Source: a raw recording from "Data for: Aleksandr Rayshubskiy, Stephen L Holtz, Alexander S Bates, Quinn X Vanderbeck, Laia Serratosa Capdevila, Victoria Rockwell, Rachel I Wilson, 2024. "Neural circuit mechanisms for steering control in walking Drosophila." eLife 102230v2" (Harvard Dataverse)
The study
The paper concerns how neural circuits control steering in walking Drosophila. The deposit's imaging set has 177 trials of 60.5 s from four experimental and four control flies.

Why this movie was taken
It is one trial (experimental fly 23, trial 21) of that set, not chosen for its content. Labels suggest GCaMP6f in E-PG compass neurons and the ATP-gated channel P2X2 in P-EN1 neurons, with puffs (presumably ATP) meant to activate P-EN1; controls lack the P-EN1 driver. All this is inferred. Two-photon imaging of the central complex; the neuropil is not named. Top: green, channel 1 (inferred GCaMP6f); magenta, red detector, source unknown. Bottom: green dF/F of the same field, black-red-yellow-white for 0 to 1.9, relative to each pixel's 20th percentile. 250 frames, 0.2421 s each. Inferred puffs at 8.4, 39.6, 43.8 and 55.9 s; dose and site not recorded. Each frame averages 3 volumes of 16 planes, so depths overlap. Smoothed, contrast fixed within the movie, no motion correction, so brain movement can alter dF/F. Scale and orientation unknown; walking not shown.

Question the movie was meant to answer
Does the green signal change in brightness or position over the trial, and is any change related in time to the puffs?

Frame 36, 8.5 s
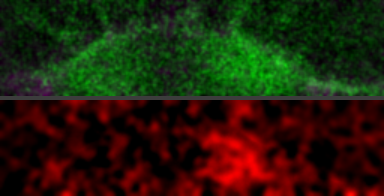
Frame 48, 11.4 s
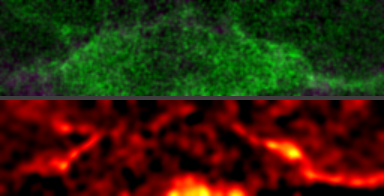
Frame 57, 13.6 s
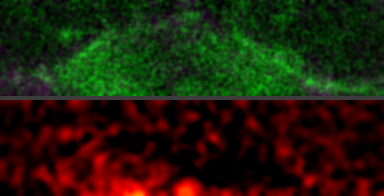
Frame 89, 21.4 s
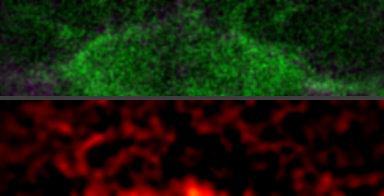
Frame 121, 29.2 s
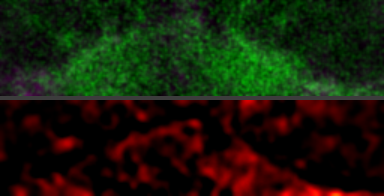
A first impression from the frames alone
E-PG activity lands at one stereotyped site after all four puffs, although the bump was drifting in opposite directions beforehand. The frames show the active lobe emptying and a midline patch appearing within about 0.3 to 0.6 s of every inferred puff (11.4, 40.6, 44.5 and 56.9 s show it). Before the second puff the lobe activity had drifted toward the midline (37.4 versus 39.6 s); before the third it was moving outward. The landing site looks the same, so it does not simply extend the existing drift. Established work has P-EN1 drive shifting the bump. A fixed landing site suits excitation of a fixed set of P-EN1 columns near the pipette (an absolute reset), whereas a rotation step should carry the starting difference through. The known kind of manipulation makes a jump expected; reset versus step is the open part.

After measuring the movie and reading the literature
ATP puffs send the compass to one place
In 17 of 17 inferred ATP puffs across four movies of three flies, compass activity landed at the same place within each movie, which the source paper's Methods already report; these movies start from too few different positions to prove by themselves that it is a reset and not a fixed-size step.

The fly's heading is carried by a bump of activity in the E-PG ring, which P-EN1 cells normally push round as the fly turns. The first reader saw all four inferred puffs in this trial send activity to one spot at the cropped lower midline and asked whether this is a reset to a place or a step of fixed size.

First, what cannot be settled here. Reset against step needs puffs given from widely different starts, and these movies lack them. In fly 23 starts span about 25 degrees; in fly 19 about 14. I had taken one fly 17 puff (52.1 s) as a different start, but in the last frame before it the weak bump lies upper-left, near the usual start, so I withdraw it. Regression slopes are near zero (fly 23 -0.25, SE 0.25; fly 19 -0.16, SE 0.08) but rest on four puffs each and a cropped ring. The drift argument also fails: in the last 0.4 s all four bumps in this trial move outward.

What is seen is the stereotyped landing. In this trial 4 of 4 puffs are followed within about half a second by the midline patch (peaks 0.65-1.29 dF/F), and the true timing ranks first of 239 circular shifts. In three further puffed experimental movies 13 of 13 puffs do the same, each movie with its own site; landing spread is 1.4-3.1 px over the four movies, against random-time medians of 31-59 px. One puffed control (nine puffs) shows no common site, and one unpuffed movie of this fly shows no patch. Tissue movement is not puff-locked. Volume averaging and the crop can blur the path and narrow the spread, but would not lock a patch to the puffs.

Some measurements go against the tidy picture. In two of four puffs the lobe was fading before the logged time, and in fly 23 the landing images correlate less with each other than the starts do.

The source paper already says it. Its Methods report that the bump tended to jump to the same location in every trial, and that puffs were hand-timed to get large jumps, which also explains the similar starts. The pipette generally sat near glomerulus 4 of the bridge. Excitation of a fixed set of P-EN1 columns is the natural cause, but was not tested here. A model of earlier work has local compass-cell stimulation relocating the bump. Verdict: patch and site confirmed, drift contrast not confirmed, reset likely but only partly supported by pixels, finding in the source paper.

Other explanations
1. Fixed rotation step from similar starts. About 13%. For: starts cluster in fly23 (25 deg) and fly19 (14 deg); the authors hand-timed puffs for large jumps, which selects similar starts; the one apparent exception was withdrawn. Against: slopes near 0 within the narrow range; the authors' 'same location in every trial' together with both clockwise (18) and counter-clockwise (35) jumps (the 18/35 counts come from one figure panel pooled over 4 flies, so directions may differ between flies).
2. Brain movement, focus shift or dye bleed-through. About 1-2%. For: no motion correction; Alexa 594 in the pipette; edge lines in dF/F. Against: no puff-locked displacement, different site per preparation, absent in the puffed control.
3. Spontaneous movement. Under 1% for the set. For: lobe sometimes fades before the puff. Against: 17 of 17 puffs, random-time tests.
4. ATP acting without P-EN1 driver. About 1-2%. For: only one control movie opened, and its bump is dim. Against: nine control puffs give no common site; the paper's driverless flies rarely jump.

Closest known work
Nearest, opened: PMC12279373 (eLife 2025; passages). Same experiment, sensor and manipulation; states same-location jumps in every trial. Left as new: only a small count and spread measurement, no new biology.
Green et al. 2019: cited there as the published procedure and prior report of PEN1-evoked jumps; not found by my searches, not opened.
PMC9286743 (passages): model reproducing Kim et al. 2017, where local optogenetic stimulation makes the bump jump to the stimulated position and persist. Same idea of relocation to a site; differs in stimulating compass cells, in a model. Kim 2017 not opened.
PMC5440168 (passages): P-EN activation excites E-PG ex vivo; no in vivo relocation in the passages read.
PMC10881397 (passages): P2X2 and ATP in the bridge, but in PFL2 cells.
PMC10881393 (passages): searched for P2X2, P-EN and ATP; only recording-solution text returned.

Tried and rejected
Opposite pre-puff drift as evidence for a reset: rejected, 4 of 4 bumps move outward in the last 0.4 s. Fly17's 52.1 s puff as a different start: withdrawn, the bump is upper-left in the last frame before the puff, against my first reading. Pre/post regression: slopes near 0 but underpowered, see above. Post-post image correlation in fly23 is lower (0.58-0.82) than its pre-pre (0.74-0.95), i.e. the landing images are not more alike than the starts by that measure, though the crop and weak patch may explain it; in fly17 and fly19 it is 0.96-1.0. Hop versus slide: frames do not decide at 0.24 s. Pre-puff decline: start-lobe mean over 13 puffs with a visible start falls from 0.82 of maximum at -0.73 s to 0.60 at -0.24 s; scaling each trace to its own pre-puff peak biases this, and hand timing or a timing offset may add; unresolved. Projection and averaging: each frame averages 3 volumes of 16 planes, which can blur a slide into a hop and merge depths, and the crop can narrow landing centroids in y; neither would make a patch locked to the puffs. dF/F is per pixel, so a fixed-pattern divisor could favour a site, but raw green rises too. An early whole-frame brightness readout averaged the wrong axes and was discarded.

